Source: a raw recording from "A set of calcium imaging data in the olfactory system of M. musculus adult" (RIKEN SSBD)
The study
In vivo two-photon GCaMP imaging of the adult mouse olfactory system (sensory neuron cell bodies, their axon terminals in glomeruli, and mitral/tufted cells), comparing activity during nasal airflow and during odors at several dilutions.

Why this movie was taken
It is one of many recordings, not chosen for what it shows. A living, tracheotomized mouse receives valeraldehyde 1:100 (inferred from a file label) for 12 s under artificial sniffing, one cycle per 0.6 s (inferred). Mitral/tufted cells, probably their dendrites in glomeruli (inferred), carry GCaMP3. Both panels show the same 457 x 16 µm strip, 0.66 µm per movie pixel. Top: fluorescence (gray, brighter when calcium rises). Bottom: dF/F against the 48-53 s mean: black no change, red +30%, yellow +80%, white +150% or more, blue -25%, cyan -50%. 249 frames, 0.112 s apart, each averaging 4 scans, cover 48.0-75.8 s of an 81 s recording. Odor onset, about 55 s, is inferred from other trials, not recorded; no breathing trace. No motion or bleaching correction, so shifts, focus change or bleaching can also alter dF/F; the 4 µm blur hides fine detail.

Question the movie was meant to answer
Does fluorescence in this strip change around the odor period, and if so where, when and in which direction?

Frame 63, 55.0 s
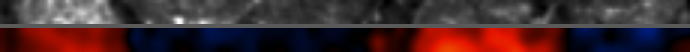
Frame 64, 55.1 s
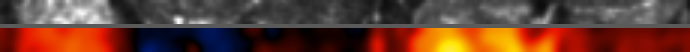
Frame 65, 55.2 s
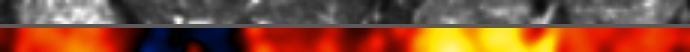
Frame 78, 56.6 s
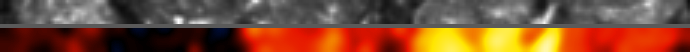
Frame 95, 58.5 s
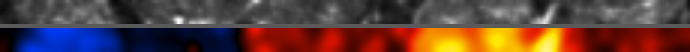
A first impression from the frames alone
Odor abolishes the sniff rhythm in the suppressed glomerulus although neighbours keep pulsing. Seen: the pre-odor swing of about 15-20% shrinks to 2-3% while over half the resting fluorescence remains, and adjacent zones still cycle every 0.6 s. A purely mechanical rhythm should shrink only in proportion to brightness. Inference: airflow-driven activity supplies a large part of the resting calcium here, and the odor removes both. GCaMP3 is a weak reporter at low calcium, so a floor effect could hide a remaining small rhythm.

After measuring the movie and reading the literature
Excited smell unit then loses its sniff rhythm
In four of four trials in one mouse, a unit of the smell centre that pulses with each artificial sniff was first excited by an odor, then dimmed and lost most of its pulsing (nearly all of it in three trials) while other excited units kept pulsing; the cause was not tested.

First what could not be tested: whether airflow drives the rhythm, and whether sensory neurons or the bulb cause its loss. That needs airflow arrest, sensory-terminal imaging, a breathing trace and other animals; none is available.

What is seen. One glomerulus pulses with each artificial sniff before valeraldehyde arrives. In four of four trials the odor first excites it, then it dims and its swing falls to 4%, 6%, 5% and 24% of the pre-odor size at 62-67 s: near-abolition in three, partial in trial 15. In trial 12 the swing goes from 17.7% to 1.1% of resting fluorescence with 60% of the fluorescence left. Scaling with brightness would leave 6-10 times more in trials 11-13. A sniff-frequency residue is detectable in three trials and not in trial 11. The loss starts some seconds into the odor, not at onset, and outlasts it by 1.6-3 s.

What it may mean. Silence following excitation suggests adaptation or block of the drive (about 60%). The strong zone gives partial support: after the odor it too lies below baseline and keeps only 2-23% of its swing, in four of four trials. Three measurements speak against a simple version. The other two excited zones kept pulsing and retained 53-84% of their swing. The silenced glomerulus had the smallest relative burst of the four excited zones. And at equal brightness its swing was smaller in the fall than in the recovery, four of four trials, so tonic signal and rhythm are not one activity, as I had first concluded from their correlation (r about 0.98). Inhibition inside the bulb is a serious rival (about 35%): zone G2 weakens during the odor in four of four trials and ends stronger than before in four of four. GCaMP3's weak response at low calcium could hide some rhythm.

Could processing produce it? Averaging four scans keeps 94% of a 1.667 Hz swing throughout. The blur mixes only nearby pixels, yet all ten sub-blocks fall together. Lateral motion is worth about 0.5%. The baseline division is constant. In trial 12 no silenced pixel is clipped to black. Offset does change the fraction of fluorescence left (60% or 41%). Slow focus change is not measurable, but other zones in the strip argue against it. The excerpt ends at 75.8 s, so full recovery is not seen.

The nearest paper opened, PMC4585128, reports peripheral adaptation of odor responses. What remains new is loss of the odor-free sniff rhythm in one glomerulus. The likely source, Iwata et al. 2017, and Lecoq et al. 2009 were not readable, so either may show it. I rate it a well-repeated single case of a known kind.

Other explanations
1. Inhibition inside the bulb (lateral, or intraglomerular recruited by the burst), sensory input intact. For: known in the bulb; the weakened G2 (45-78% of pre-odor swing during the odor, 4 of 4 trials; no clear burst, 0.99-1.03 times) is stronger than before at 67.5-70 s in 3 of 4 and at 71-75.8 s in 4 of 4, as release from inhibition predicts; the smaller swing at equal brightness during the fall fits too. Against for G1: slow onset after excitation, and outlasting the odor. About 35%.

2. GCaMP3 floor hiding a remaining rhythm. For: the zero-swing intercept lies near the floor; a weak sniff-frequency residue is detectable in 3 of 4. Against: it cannot cause the dimming, so it only adds to another cause. About 30% that it hides a substantial rhythm. Untested.

3. Motion or focus. Against: a 1 px shift changes G1's mean by only 0.4-0.6%; all sub-blocks fall together; other zones keep rhythm; recovery in 4 of 4. Axial shift not measurable. Under 3%.

4. Rhythm merely scaling with brightness. Against: predicts 6-10 times the measured swing in trials 11-13. Under 3%.

5. Display or averaging (see full report). Under 2%.

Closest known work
Nearest opened: PMC4585128 (GCaMP2, mouse mitral/tufted and juxtaglomerular cells): a 30 s odor reduces later odor responses but not responses to nerve stimulation, so adaptation is mostly peripheral. Same: glomerular layer, recent odor weakens later drive. What is left as new: here the lost signal is the odor-free sniff rhythm, with fluorescence below rest, in one glomerulus.

Lecoq et al. 2009 (PMC6666444; attempted, a check, not open; described): fast peripheral adaptation of glomerular responses at high odor concentration. Probably the closest mechanism; original not read.

PMC6597857 (opened): odor-linked suppression with GCaMP6f is detectable only when baseline activity is high. Differs: 0.25 Hz inhalation, few clean-air responses.

PMC11908152 (opened, passages): some mitral/tufted glomeruli are suppressed by odor, attributed to inhibition; awake mice. No rhythm loss found in the passages read.

PMC7378796 (opened): mitral/tufted and sensory-neuron signals lock to sniffing, and odors can inhibit these cells. No post-excitation loss of locking found in the passages read.

PMC8474650 (opened): the bulb adds to adaptation beyond its input, supporting the bulbar rival.

PMC4672005, PMC3610170 and PMC7335155, opened: adaptation, sniff-locked responses and sensory-neuron antagonism; passages read do not report this.

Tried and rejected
Proportional brightness scaling: rejected in trials 11-13 by injecting the pre-odor rhythm. Rhythm moved to another frequency: no other peak in 62-67 s exceeds 0.022, against 0.09-0.10 before. Lateral motion: drift at most about 0.9 px, sniff-frequency shift up to 0.85 px, worth only about 0.5% of G1's mean. Duplicates, saturation, clipping: not relevant. Onset-locked suppression of G1: rejected, excitation comes first. 'Dimming and rhythm loss are one quantity' (my earlier wording): rejected by the fall/recovery difference in 4 of 4 trials. 'Every excited zone becomes refractory': rejected, G3 and far do not. Phase: during the odor the rhythm of G1 and of the strong zone runs about 0.2 cycle earlier than before; not interpreted without a breathing trace.

